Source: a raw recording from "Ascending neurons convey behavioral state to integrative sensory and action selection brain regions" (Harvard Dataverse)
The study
A screen of ascending neurons, which project from the ventral nerve cord to the brain, in adult Drosophila. Axons are imaged in the neck connective while a tethered fly behaves on a ball, spontaneously or after puffs.

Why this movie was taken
It is one of 50 driver-line videos, collected to compare neuron activity with behavior; different lines are not replicates or controls. SS31480 split-Gal4 drives OpGCaMP6f (cyan, calcium) and tdTomato (red, activity-independent); overlap looks whitish. Top: side camera, adult female facing right. Bottom: synchronized two-photon cross-section of the connective, about 0.13 µm/pixel horizontally; vertical scale unknown. White outlines and magenta numbers are burned-in ROI marks. The excerpt is 0-9.97 s at 30 frames/s; the two-photon image updates only about 4.3 times/s. A CO2 puff comes from a needle in front at 4.7-6.8 s (±0.2 s). The panel is noisy, compressed and not dF/F, so small calcium changes can be hidden; black or warped margins are probably padding or motion correction.

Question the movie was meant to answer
What does the fly do before, during and after the puff, and does fluorescence in the marked axons change with behavior or the puff?

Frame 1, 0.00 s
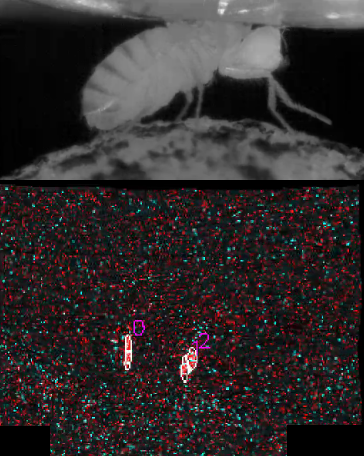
Ascending neurons carry information from the leg and body circuits of the ventral nerve cord up to the brain, so the brain can know what the body is doing. In this fly, the SS31480 driver labels a small set of them, and the neck connective is cut optically in cross-section, so each axon appears as a small profile: one on one side, a close pair on the other. tdTomato shows where the axons are whatever their activity. OpGCaMP6f brightens when spikes let calcium into the axon, and typically lags and outlasts the firing, so it reports bouts of activity rather than single spikes. The experiment asks whether these axons follow the fly's own movements, the coming CO2 puff, or neither.

Before the puff, the tethered female stands over the ball with one foreleg planted and the other reaching forward, its tip clear of the surface, while legs farther back support her. That could be a step in progress, a held posture or the start of another foreleg movement; one frame cannot separate these. Within the outlined axons, tdTomato is visible but OpGCaMP6f does not clearly rise above the noise, which fits low calcium at this moment, though weak activity could be hidden.

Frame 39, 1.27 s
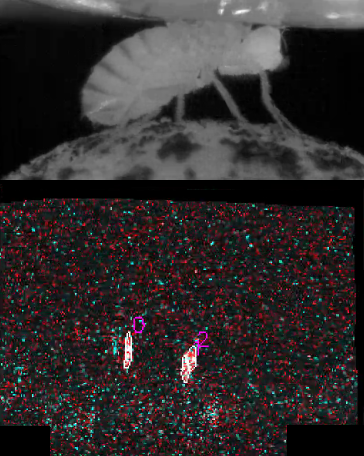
The fly is moving on its own, more than three seconds before the puff, so motor circuits in her ventral nerve cord are already active. The reaching foreleg was not a held posture: a foreleg is at head height by 0.03 s and swings down and up again within about 0.1 s. The forelegs later fold under the head, swing forward together off the ball and land again while the middle and hind legs support her. Her middle legs also change footing. The ball turns in bursts from about 0.2 s, first one way and then the other, with its near face moving farthest, so she is pushing on it and probably turning from side to side. Normal walking usually alternates the left and right forelegs, so the joint lift suggests stepping mixed with reaching or a brief attempt at grooming; I see no clear rubbing.

The marked axons keep their tdTomato signal, but OpGCaMP6f does not rise convincingly inside the outlines. A faint, flickering OpGCaMP6f patch lies just outside the single axon's outline; it could be another neurite or imperfect channel alignment. These leg movements therefore evoke no obvious calcium rise, though a small or delayed one could be hidden.

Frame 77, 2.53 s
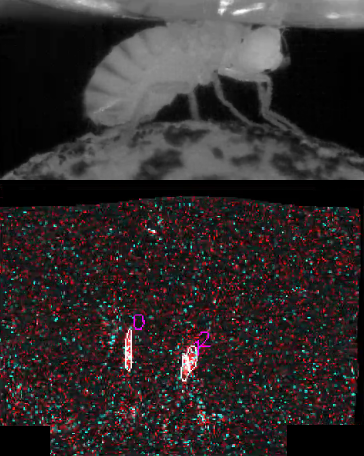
The fly alternates between standing and short bouts of pushing, with no puff yet. From both forelegs down, she swings one forward to head height, then holds both out in front of her at times while the legs behind carry her. The forelegs next fold back beneath the head, one reaches forward once more at about 2.4 s, and by 2.53 s both are down. The ball is almost still until 1.5 s, then moves toward her head until about 1.95 s, toward her tail until about 2.3 s, and briefly toward her head again. She is therefore driving it in small alternating pushes rather than walking steadily. Because the ball moves headward while both forelegs are held out, her middle and hind legs must be doing that pushing. Reaching or an incomplete grooming attempt still fits the forelegs, though no rubbing is clear.

Thin profiles carrying both OpGCaMP6f and tdTomato appear near the top of the connective, vanish as the forelegs fold, and partly return. Around that fold, all the outlined axons also shift sideways together. Because tdTomato appears too, tissue moving through the imaging plane probably explains these profiles better than calcium does. The outlined axons still show no convincing OpGCaMP6f rise, so even vigorous foreleg movement has not visibly recruited them.

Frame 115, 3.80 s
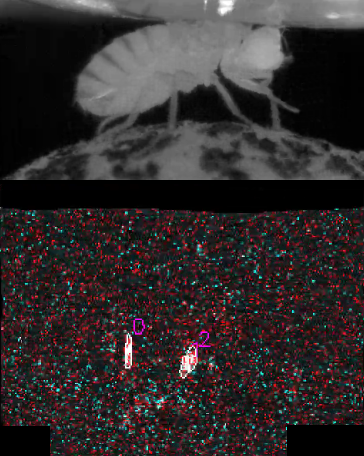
The fly has moved into more coordinated stepping, still before the puff. She starts with both forelegs down and the ball nearly still. From about 2.8 s the forelegs swing forward, sometimes to head height, usually one at a time while the other stays planted, but both are off the ball together at about 3.2 s. A middle leg curls under the thorax in swing as neighbouring legs bear her weight, and her hind legs extend and reset as the abdomen lifts clear of the ball. The ball turns in bursts, most of them carrying its surface toward her tail, as forward walking would drive it, with turning mixed in and short reversals between them. This favours walking with unusually high foreleg reaches over grooming for this stretch.

Leg circuits throughout the ventral nerve cord must therefore be active, yet the outlined axons show no convincing OpGCaMP6f rise. The patch beside the single axon keeps flickering and is lost by the end, while a diffuse one appears deeper between the axons. Neither tracks the steps clearly, and the connective is shifting, so moving tissue or noise remains likely. Stepping alone probably drives these axons weakly, if at all.

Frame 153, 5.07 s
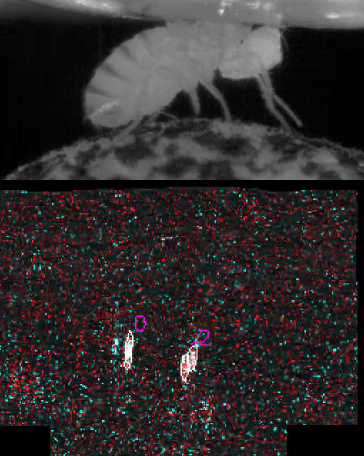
The fly is walking forward as the puff begins, then reverses the ball about a quarter of a second later. A thin filament lying on the ball is carried from in front of her forelegs to beneath her thorax between 4.43 and 4.63 s, and on beneath her abdomen by 4.9 s, so her legs are driving the surface toward her tail. From about 4.95 s the surface runs toward her head instead, carrying the filament and her planted middle foot with it; its near face travels nearly half a body length by 5.1 s. Backing combined with a turn toward the viewed side would do this. Avoidance of the gas is a plausible trigger, since moonwalker descending neurons become active before brief backward walking in other work (PMC6197219), but she made shorter reversals before any gas.

OpGCaMP6f now begins to climb in the single axon, over the samples from 4.47 to 4.93 s, without a matching gain in tdTomato. The patch beside it brightens about twofold in the same samples. Both begin at about or just before the earliest likely gas onset, during forward stepping, so the puff need not have started them. The near axon of the pair may brighten slightly; the other does not. Thin profiles near the top of the connective reappear briefly, but they carry tdTomato too, so moving tissue still fits them best.

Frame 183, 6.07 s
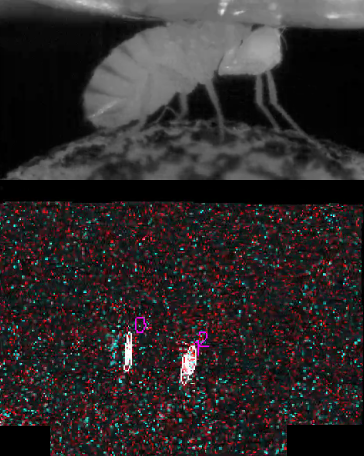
During the first second of the puff the fly keeps backing or turning, then stops. The near face of the ball runs toward her head again from 5.25 to 5.45 s and at about 5.55-5.65 s, faster low on the ball than at its top, so this is mostly a turn toward the viewed side with little net backing. Her middle legs change footing under the thorax, a foreleg makes a last reach at 5.60 s, and by 5.74 s the forelegs and near middle leg are planted. From about 5.9 s she and the ball are almost still, and her head has changed pose on the neck. In other work, air flow and CO2, both sensed largely by the antennae, can suppress walking, so brain commands may have silenced her stepping circuits. But the ball also nearly stopped before any gas, so a spontaneous pause remains possible.

The single axon shows the clearest calcium signal so far: OpGCaMP6f fills its outline between 5.17 and 5.87 s, brightest through 5.63 s, while tdTomato does not rise and the pair changes little. The patch beside it is also bright at 5.17-5.4 s, then fades sooner. This axon is therefore active around the reversal, the turn and the early puff. Gas, backing, turning and the preceding walk overlap here, so its trigger cannot be singled out.

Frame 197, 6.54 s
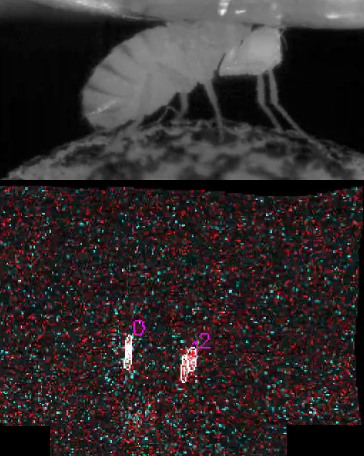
The fly holds her halt while the CO2 is still on, so her stepping circuits stay quiet while postural motor neurons probably keep her legs braced. Both forelegs and the visible middle legs keep their footing and the ball does not move; only the abdomen tip and a hind leg shift slightly. The pause has now lasted over half a second, longer than a gap between steps. That fits suppression by the puff, but one trial cannot exclude a spontaneous rest.

The single axon stays bright with OpGCaMP6f at 6.10 s and begins to dim by 6.33 s, although the gas is still on and she is not moving. Calcium left over from the backing and turning, or a transient response to the arrival of the gas, fits this fading; a signal that simply reports CO2 or the halt should have held. The patch beside it has already fallen close to its earlier level. The pair shows no clear change. A diffuse patch deeper in the connective appears with both OpGCaMP6f and tdTomato, which favours tissue entering the imaging plane over calcium.

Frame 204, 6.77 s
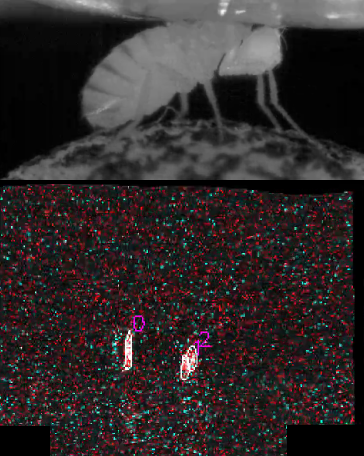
The fly stays halted through the last part of the puff, with her legs planted and the ball still. Her stepping circuits therefore remain quiet about 0.9 s after she stopped, and postural motor neurons are probably still bracing her legs. The gas is due to end at about 6.8 s, give or take 0.2 s, so this stretch cannot yet show whether the CO2 is what holds her still.

The single axon keeps dimming: in the one sample of the connective here, at 6.57 s, its OpGCaMP6f has fallen most of the way back toward its level during early stepping, while tdTomato stays strong. The calcium event is thus ending under constant gas and a constant posture, so it tracked something earlier: the movement, or the start of the puff. The patch beside the axon is slightly clearer in this sample, but by less than its usual flicker, and the outlines and the deeper patch change shape too, so shifted tissue could explain that. The pair shows no convincing OpGCaMP6f rise.

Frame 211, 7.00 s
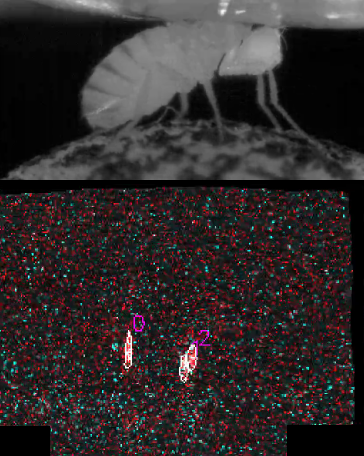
The fly stays halted as the puff reaches its scheduled end, about 1.1 s after she and the ball became still. All visible legs keep their footing and neither head nor abdomen visibly moves, so her stepping circuits have not restarted. The gas is probably off by 7.00 s, but only just, and CO2 may linger around the antennae. Her continued stillness therefore does not yet separate suppression by the puff from a pause that outlasts it.

The one new sample of the connective, at 6.80 s, shows the single axon's OpGCaMP6f back at its pre-puff level, about 0.9 s after she stopped, with tdTomato still filling the outline. Its calcium event is over, and the end of the gas evokes no obvious new one. The patch beside it shrinks to a small spot, as fading calcium in a neighbouring neurite would, although the outlines and tissue edge also shift in this sample. The deeper patch becomes more diffuse, which fits tissue moving through the imaging plane. The pair shows no convincing change.

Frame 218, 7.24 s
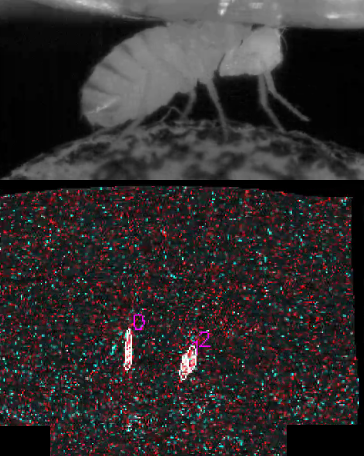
The fly breaks her halt about 0.4 s after the puff's scheduled end, so her leg motor circuits are active again after roughly 1.2 s of stillness. She holds still until 7.14 s. By 7.17 s a middle leg has bent under the thorax, and by 7.24 s one foreleg has lifted forward off the ball while the other bears weight. The planted feet and the ball also shift slightly toward her head, so this is more than a foreleg reach, but it is too brief to tell stepping from a change of posture. The timing fits release from suppression by the puff, yet a spontaneous pause could end here too.

The only new sample of the connective appears by 7.04 s, before she moves, so it cannot show whether the axons respond to the restart. The single axon stays near its pre-puff OpGCaMP6f level. The outlined pair looks brighter largely because its outlines crowd together, with no convincing rise. The patch beside the single axon lengthens into a slanted streak without brightening while she is still motionless, so tissue shift at least affects its shape.

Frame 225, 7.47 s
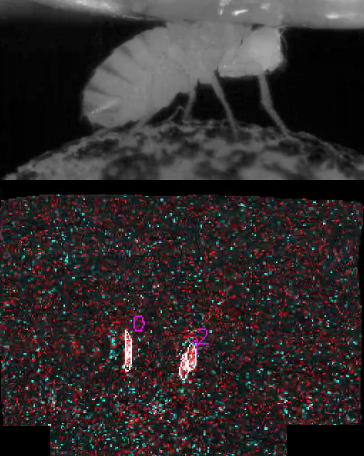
The fly's restart now looks like stepping rather than a single change of posture. One foreleg reaches forward by 7.27 s, comes down by 7.34 s, then a foreleg lifts again at 7.40 s and lands by 7.47 s, with support from the other foreleg each time. The two reaches are about 0.13 s apart: quick cycling if one leg makes both, or slower alternation if the forelegs take turns; overlap hides which. The planted forefoot and near middle foot drift slightly toward the head, and the ball seems to move with them, as backing would produce. Reverse stepping after CO2 is plausible, but the shift is too small to be sure.

The only new sample of the connective, visible by 7.27 s, shows no convincing OpGCaMP6f rise in the outlined axons. It overlaps at most the first step, so a slower calcium response could still follow. The patch beside the single axon straightens and the deeper one spreads as the tissue edge shifts, again favouring motion.

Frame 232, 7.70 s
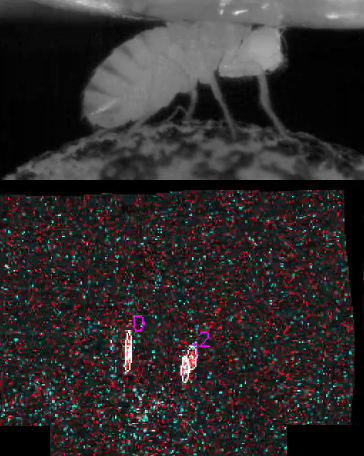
The fly's restart stalls: after two quick foreleg reaches she stands again, so her stepping circuits gave a short burst rather than a return to walking. Both visible forward legs stay planted from 7.47 to 7.70 s, longer than the roughly 0.13 s between the two reaches, and the ball barely turns. The planted feet and ball settle very slightly toward the tail, undoing only about a sixth of the headward shift made during the restart. A small net shift toward the head therefore remains, so a brief backward step or turn is still possible, as is a simple adjustment of footing. Stopping again after the gas should be off suggests either lingering suppression or a fly that is simply resting between short bouts.

The one new sample of the connective, visible by 7.50 s, probably spans the second reach. The outlined axons keep tdTomato but still show no convincing OpGCaMP6f rise, so the restart has not visibly recruited them, though a later rise could be missed. The patch beside the single axon fades and the deeper one tightens as the tissue edge shifts, again favouring motion over calcium.

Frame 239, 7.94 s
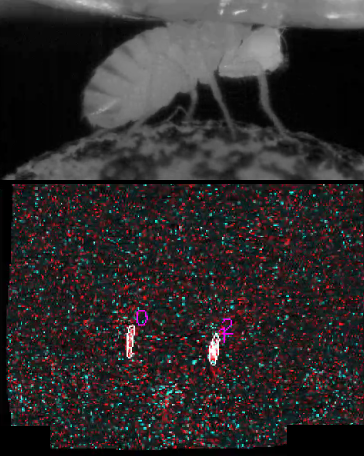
The fly remains standing after her brief restart, so her stepping circuits have now been quiet for nearly half a second while postural motor neurons probably keep her legs braced. All visible feet hold their places, the ball does not turn, and neither head nor abdomen visibly moves. More than a second after the gas was due to end, this fits a fly resting between short bouts at least as well as lingering suppression by CO2.

The one new sample of the connective, visible by 7.74 s, comes within about 0.3 s of the last foreleg landing, when slow calcium from the restart could still show. The outlined axons show no convincing OpGCaMP6f rise; the pair looks solid mainly because its outlines overlap. tdTomato trails just beyond that pair, and the spacing between the axons widens although the fly is still. That suggests internal tissue movement or image warping, not activity.

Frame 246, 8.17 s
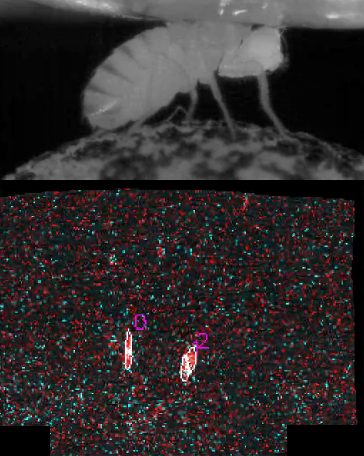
The fly keeps standing, now about 0.7 s after her last foreleg landed, so her stepping circuits remain quiet. Her visible feet, head and abdomen hold their positions and the ball does not turn. By now more than a second has passed since the gas was due to end, and this second pause increasingly resembles ordinary rest between bouts, though a lasting effect of CO2 cannot be excluded.

The one new sample of the connective, visible by 7.97 s, shows more tdTomato filling the outlined pair but no convincing OpGCaMP6f rise. Because tdTomato does not report activity, the axons have probably come better into the imaging plane. The spacing between the single axon and the pair shrinks by about 30%, reversing the recent widening, while small spots with both markers appear nearer the top of the connective and the deeper patch disperses. Internal movement or warping explains this better than calcium, and the earlier brief restart still has no visible delayed response.

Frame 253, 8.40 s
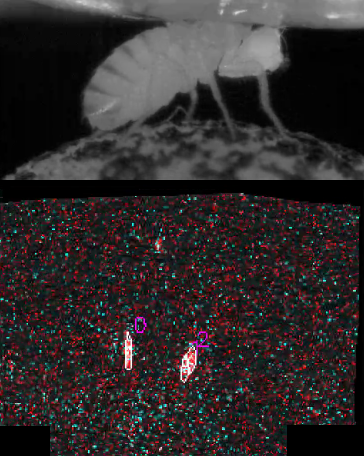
The fly is still resting on planted legs, now about 0.9 s after her last foreleg landed and roughly 1.6 s after the gas was due to end. Her stepping circuits stay quiet: feet, head and abdomen hold their places and the ball does not turn. This second pause is approaching the length of the first, about 1.2 s, although no gas is being delivered, so stillness in this fly does not need an ongoing puff. A lingering effect of CO2 remains possible.

The one new sample of the connective, visible by 8.20 s, shows tdTomato in the outlined axons and no convincing OpGCaMP6f rise, much as in the previous sample. Rest therefore looks no different from the brief restart. Near the top of the connective, one of the two small spots sharpens into a short profile with both markers while the other is lost. Its return near earlier sites suggests a real thin neurite drifting through the imaging plane, rather than calcium activity.

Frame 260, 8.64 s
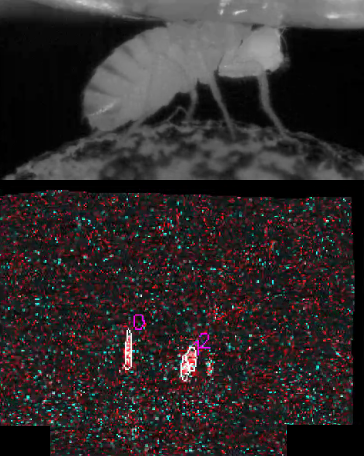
The fly keeps resting on planted legs, now almost 1.2 s after her last foreleg landed, so this second pause has become about as long as the one during the puff. Feet, head, abdomen and ball all stay still, so her stepping circuits remain quiet while postural motor neurons probably hold her up. With the gas due to have ended about 1.8 s ago, ordinary rest between bouts is an increasingly good explanation, though one trial cannot exclude a lasting CO2 effect.

The one new sample of the connective, visible by 8.44 s, still shows tdTomato and no convincing OpGCaMP6f rise in the outlined axons. A small profile with both markers appears just beyond the pair, on the side away from the single axon, while the thin profile near the top is lost. Because tdTomato appears there too and the tissue edge changes shape, a neurite entering the imaging plane, or part of the pair displaced by warping, explains it better than calcium.

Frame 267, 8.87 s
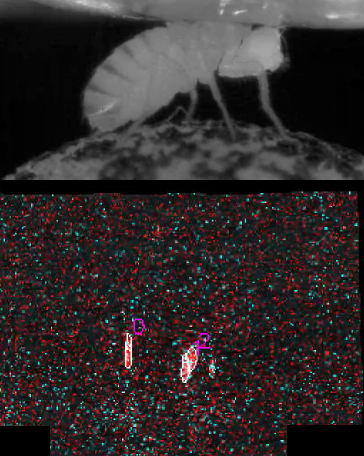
The fly keeps resting with her legs planted, about 1.4 s after her last foreleg landed, so this second pause has now outlasted the roughly 1.2 s halt during the puff. Feet, head, abdomen and ball all hold still, which means her stepping circuits stay quiet some 2 s after the gas was due to end. A long stop therefore needs no ongoing CO2, and the earlier halt is weaker evidence for suppression by the puff, though an aftereffect is still possible.

The one new sample of the connective, visible by 8.67 s, shows tdTomato filling the outlined axons and no convincing OpGCaMP6f rise. The small profile beyond the pair persists in nearly the same place, with both markers, while the pair remains filled. That makes noise or a displaced piece of the pair less likely and a separate thin neurite more likely. Its OpGCaMP6f looks slightly clearer, but the change is too small and noisy to call calcium, especially with the fly motionless.

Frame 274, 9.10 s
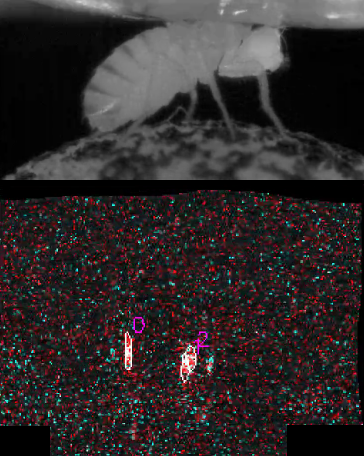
The fly is still resting, about 1.6 s after her last foreleg landed and 2.3 s after the gas was due to end. Her feet, head, abdomen and ball hold their places, so her stepping circuits remain quiet while her legs keep supporting her. The pause simply lengthens, which adds no new evidence for or against an aftereffect of CO2.

The one new sample of the connective, visible by 8.90 s, shows tdTomato in the outlined axons and again no convincing OpGCaMP6f rise. The small profile beyond the pair appears for a third sample in a row, slightly nearer the pair, which strengthens the case for a real thin neurite. OpGCaMP6f now dominates it more clearly over tdTomato. A modest calcium rise is possible, and would be unrelated to any visible movement, but the tissue edge has changed shape in the same sample and a faint profile with both markers has appeared deep in the connective, so a shift through the imaging plane is at least as likely.

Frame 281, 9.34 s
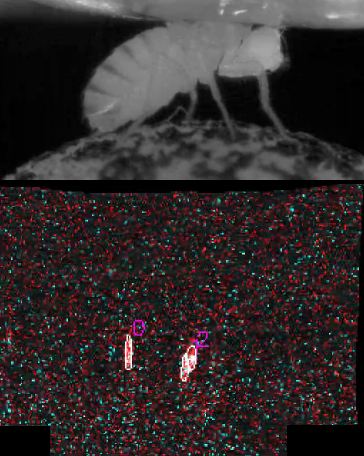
The fly keeps resting, now about 1.9 s after her last foreleg landed and 2.5 s after the gas was due to end. Her planted feet, head, abdomen and the ball stay in place, so her stepping circuits remain quiet; the longer pause still cannot separate ordinary rest from a CO2 aftereffect.

The one new sample of the connective, visible by 9.14 s, shows tdTomato in the outlined axons and no convincing OpGCaMP6f rise. The small profile beyond the pair, present in the three previous samples, is now lost in the noise, and the faint one deep in the connective goes with it as the tissue edge changes shape. Decaying calcium could dim OpGCaMP6f but would leave tdTomato in place, so loss of both markers at separate sites points to neurites leaving the imaging plane. That weakens the modest calcium rise I considered at 9.10 s, although the profile's tdTomato was already weak.

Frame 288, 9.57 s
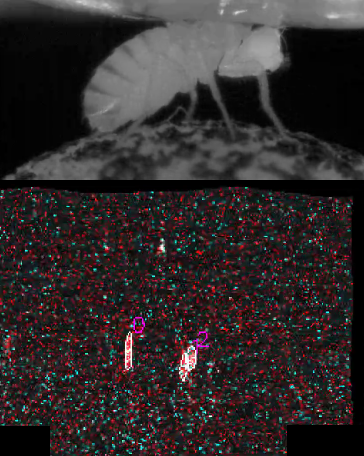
The fly is still resting, now about 2.1 s after her last foreleg landed and 2.8 s after the gas was due to end. Her planted feet, head, abdomen and the ball hold their places, so her stepping circuits remain quiet while postural motor neurons probably keep her braced.

The one new sample of the connective, visible by 9.37 s, shows tdTomato in the outlined axons and no convincing OpGCaMP6f rise. A short profile carrying both markers returns near the top of the connective, close to where a thin neurite has come and gone before. The tissue edge changes shape in the same sample and the fly has not moved a leg, so the neurite has probably drifted back into the imaging plane rather than become active. Its return during rest also supports reading the similar profiles around puff onset as tissue movement. Sparse OpGCaMP6f spots beyond the pair are too weak to confirm that the profile lost at 9.34 s is back.

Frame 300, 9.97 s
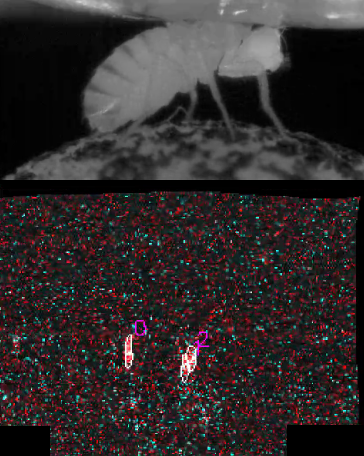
The fly ends the excerpt still resting, about 2.5 s after her last foreleg landed and 3.2 s after the gas was due to end. Feet, head, abdomen and ball all hold their places, so her stepping circuits remain quiet; this pause is now about twice as long as the halt during the puff.

Two new samples of the connective, visible by 9.64 and 9.84 s, show tdTomato in the outlined axons and no convincing OpGCaMP6f rise. The thin profile near the top loses both markers in the first sample and stays lost in the second, as expected if the neurite left the imaging plane. Weak, diffuse OpGCaMP6f speckle deep to the axons has no clear outline to tie it to a neurite.

Across the trial, the single axon had one clear calcium event, climbing before and around puff onset, strongest as she backed and turned, and gone during the halt. It is also slightly dimmer in this long rest than during early stepping. That fits an axon carrying movement, a puff-related signal or both; one event cannot choose. The brief restart gave no comparable rise, and the pair shows no convincing link to behavior or CO2 in this noisy panel.

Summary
Ascending neurons report what the ventral nerve cord's leg and body circuits are doing to the brain. Here SS31480 axons are cut in optical cross-section in the neck: tdTomato shows where they are, and OpGCaMP6f brightens as spikes admit calcium.

From 0 to about 2.8 s the fly alternates standing, foreleg reaches and short pushes that turn the ball both ways. She then steps more regularly, mostly forward. The puff starts at 4.7 s. From about 4.95 s the ball reverses and its surface runs toward her head, as in backing combined with a turn; until about 5.7 s it is mostly turning. From about 5.9 s she and the ball are nearly still. She stays halted past the puff's scheduled end at 6.8 s, moves again at 7.17 s, makes two quick foreleg reaches and lands at 7.47 s. She then stands until 9.97 s.

The single outlined axon has one clear calcium event. Its OpGCaMP6f climbs from about 4.5-4.7 s, is strongest at 5.2-5.6 s, and returns to its earlier level by 6.8 s, without a tdTomato rise. The pair shows no convincing change.

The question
The movie answers this partly. She reaches and steps before the puff, reverses and turns soon after it begins, halts by about 5.9 s, restarts briefly at 7.17-7.47 s, then rests. Whether CO2 caused the reversal or halt is unresolved: she made shorter reversals and a pause before the gas, and her later gas-free pause lasted twice as long.

Fluorescence does change, in one marked axon. The rise overlaps the end of forward walking, puff onset, backing and turning, and fades during the halt while the gas is still on, so it does not simply report CO2 or standing still. It may begin just before the gas, and the brief restart evokes no similar rise. One event cannot separate movement from puff. The panel is noisy, clipped at its brightest and not dF/F, and outlines partly cover the axons, so smaller changes could be hidden.

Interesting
1. A patch with mainly OpGCaMP6f beside the single axon brightens about twofold with it, from 4.47 to 5.6 s, and fades slightly sooner. It could be an unoutlined neurite driven by the same input. That the two rise together is fairly sure; what the patch is remains uncertain, since tissue shifts change its shape. Test: outline it, correct motion with tdTomato and compare dF/F across many bouts.

2. The axon's event coincides with backing and turning. In other work, a different ascending type, the dorsal moonwalker ascending neurons, follows pushing down by the legs (PMC6197219), so this axon might carry a particular leg action rather than walking in general. Confidence is low with one event. Test: align dF/F to spontaneous reversals and turns without gas, and to puffs while the fly stands still.

3. The connective shifts and thin neurites enter and leave the plane while her legs are still (8.17-9.64 s). Gut, proboscis or neck-muscle movement could push it. That motion occurs, or is warping, is fairly sure; its source is a guess. Test: fast volumetric imaging with proboscis and neck video.

